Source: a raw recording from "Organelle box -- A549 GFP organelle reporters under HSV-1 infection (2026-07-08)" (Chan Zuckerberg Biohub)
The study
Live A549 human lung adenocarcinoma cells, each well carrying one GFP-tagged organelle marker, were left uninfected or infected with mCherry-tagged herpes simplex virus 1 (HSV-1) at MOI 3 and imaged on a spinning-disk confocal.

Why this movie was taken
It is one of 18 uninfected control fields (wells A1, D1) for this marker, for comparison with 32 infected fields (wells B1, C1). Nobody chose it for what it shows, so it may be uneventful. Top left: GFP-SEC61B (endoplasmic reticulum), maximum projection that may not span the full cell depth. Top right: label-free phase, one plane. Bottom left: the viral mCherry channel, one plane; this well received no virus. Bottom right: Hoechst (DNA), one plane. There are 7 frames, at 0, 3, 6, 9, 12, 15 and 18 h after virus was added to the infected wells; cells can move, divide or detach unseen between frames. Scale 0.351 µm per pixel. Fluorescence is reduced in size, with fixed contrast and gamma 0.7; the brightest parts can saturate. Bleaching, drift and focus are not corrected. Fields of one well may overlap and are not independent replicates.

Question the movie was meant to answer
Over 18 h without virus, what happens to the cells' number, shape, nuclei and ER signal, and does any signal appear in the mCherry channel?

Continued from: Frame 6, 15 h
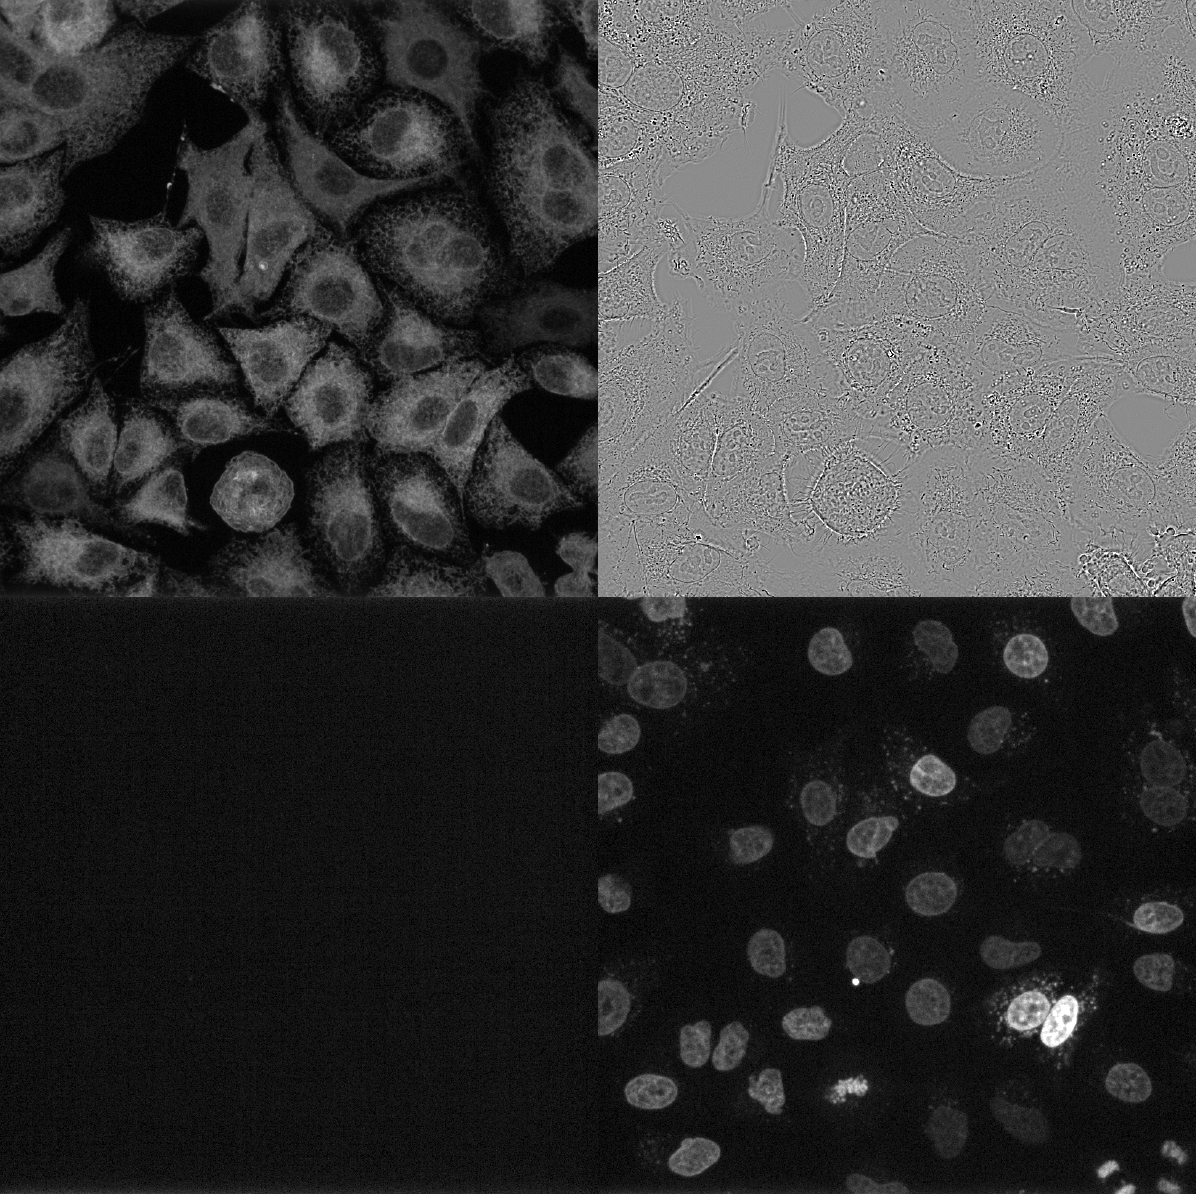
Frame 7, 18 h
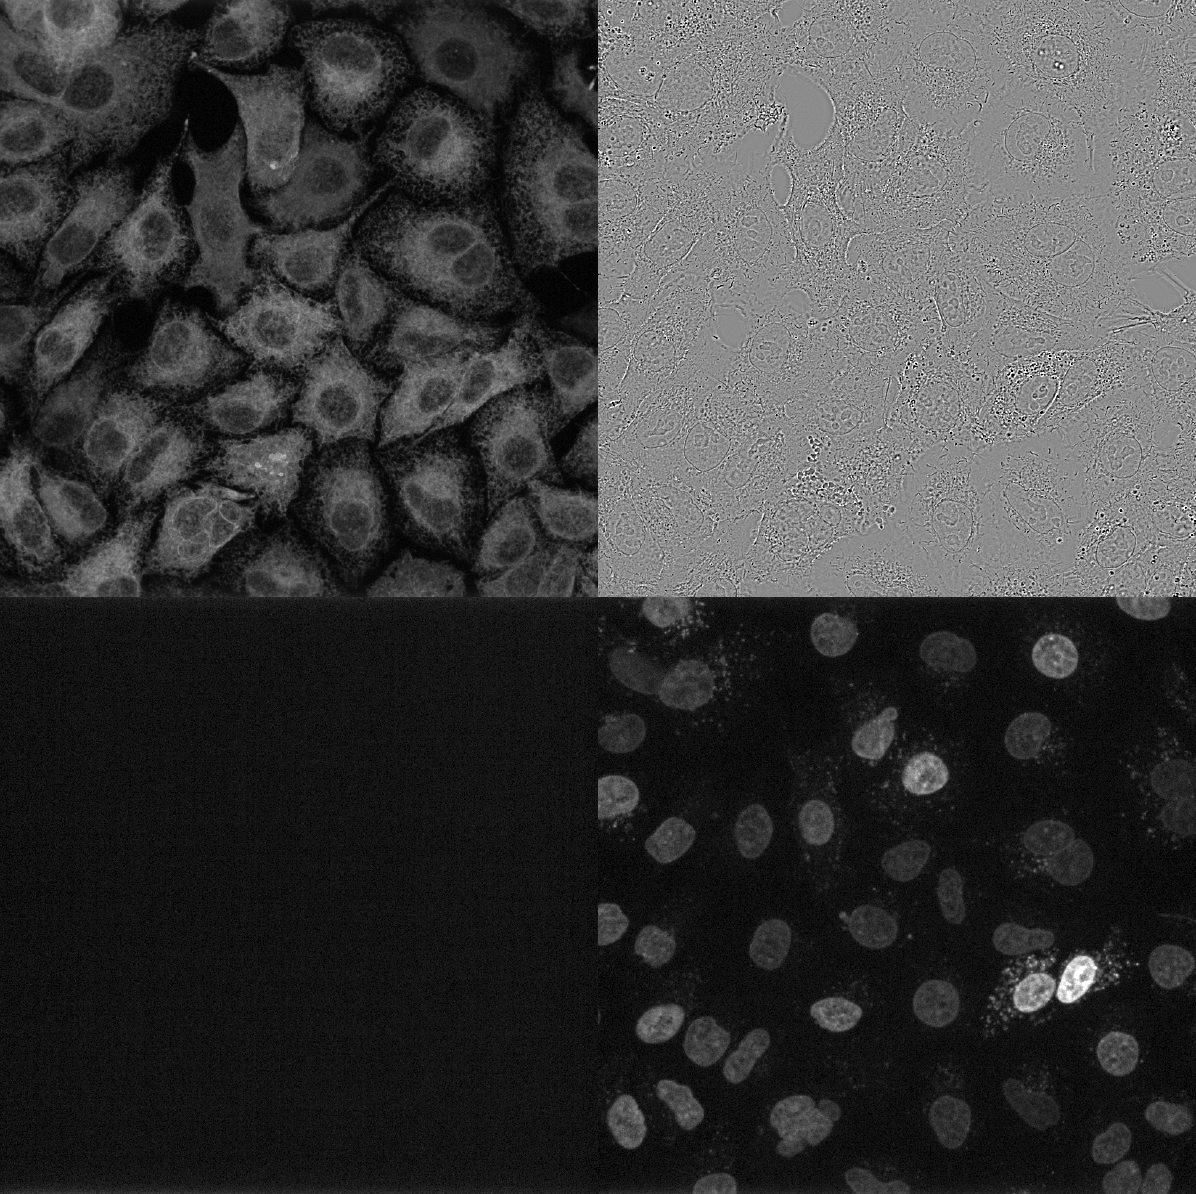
The suspected tetraploid mitosis has ended, apparently without sharing out its chromosomes. Near where the round cell stood, one cell now holds a lobed chromatin mass split into about four compartments, each rimmed by SEC61B. Its neighbour has ER with bright clumps but no nuclear outline or Hoechst signal. Envelope probably re-formed around scattered chromosome groups, as after slippage or multipolar mitosis, while the furrow pinched off an anucleate fragment; an out-of-plane nucleus is less likely, since the ER shows no nuclear void.

Normal divisions finish alongside it. The two anaphase pairs at lower right are now four interphase nuclei, and a large central cell is replaced by two smaller ones, probably sisters. The upper-central binucleate cell keeps both nuclei, supporting furrow failure.

The cell with the bright ER spot has crawled about 35 µm upward, its nucleus still bearing the knob it had as a bridge partner. The other partner's nucleus has left the field, but its Hoechst thread still shows at the right edge. Division, immigration and spreading have brought cover to almost 90% of the field. The mCherry channel stays at background throughout, so these nuclear abnormalities arise without virus.

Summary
These uninfected A549 cells crawl, spread and divide, turning a loose island covering about 40% of the field into a nearly continuous layer covering almost 90%. Their SEC61B-labelled ER remains a connected system: nuclear envelope, dense perinuclear ER and a peripheral network that opens as cells flatten. Two cells at 0 h shared a chromatin bridge that had broken by 3 h, probably under opposing traction; both nuclei kept a stub, and one still trailed a Hoechst thread at 15 h. Two rounded cells at 0 h were probably fresh daughters. Migration and shape change dominated to 6 h, with some immigration. By 9 h one cell was in telophase and another had probably divided between frames; the telophase daughters had oval nuclei and lacy ER by 12 h, when a further cell was in cytokinesis. More divisions were caught at 15 h, including two anaphase or telophase pairs that became four interphase nuclei by 18 h. Not every division succeeded. One upper-central cell held two nuclei at 15 and 18 h, probably after its furrow failed, and a rounded, probably tetraploid cell in mitosis at 15 h was apparently replaced by a cell with one lobed, compartmented nucleus and an anucleate-looking neighbour.

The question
The movie answers this clearly for this field, partly for the condition. Visible nuclei, edge-cut ones included, rise from roughly 30 at 0 h to about 46 at 18 h, through division, shown at 9, 12 and 15 h, and immigration, so the rise is not a proliferation rate. Cells spread, change shape and pack together. Most nuclei stay oval with envelope-rimmed outlines, apart from mitotic, binucleate, knobbed and lobed exceptions. The ER stays reticular in interphase and reorganises in mitosis. Mean ER signal within cells falls by about a quarter, mostly in the first 9 h, and falls by about a fifth in two other uninfected fields; flattening, bleaching or lower expression could each cause this. Nuclear Hoechst brightness roughly halves, partly because mitosis shares out dye. The mCherry channel shows only background in every frame, whereas it rises clearly from 9 h in an infected field. No clear death is seen, though detachment between frames could be missed.

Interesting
1. Binucleate cells differ in fate. The upper-right one never visibly divided (0–18 h), while the lower one probably entered mitosis at 15 h and failed. This could reflect variable tetraploid arrest; A549 cells carry wild-type p53 (PMC6835885), but in other tetraploid cells p53 did not block mitotic entry and instead limited multipolar mitosis (PMC3208627). Moderately sure of the pattern, unsure of the cause. Test: image every few minutes with H2B and FUCCI reporters, with and without p53 knockdown.

2. The two bridge partners keep lasting marks. One nucleus has a knob from 0 to 18 h; the other trails a Hoechst thread, clear at 9, 12 and 15 h and visible at the field edge at 18 h. Neither visibly divided. The stubs may persist until mitosis, when such DNA is heavily damaged in other cells (PMC7347108). Moderately confident of identity, since tracking crosses gaps. Test: lamin staining, cGAS and γH2AX after continuous tracking through the next division.

3. The close pair at lower right keeps very bright Hoechst and cytoplasmic specks without visibly dividing, while other nuclei look dimmer. This could mean poor dye efflux, high DNA content or dye-induced arrest. Confident of the contrast only. Test: ABCG2 inhibition, fixed DNA quantification, lysosome co-staining and a dye-free control.

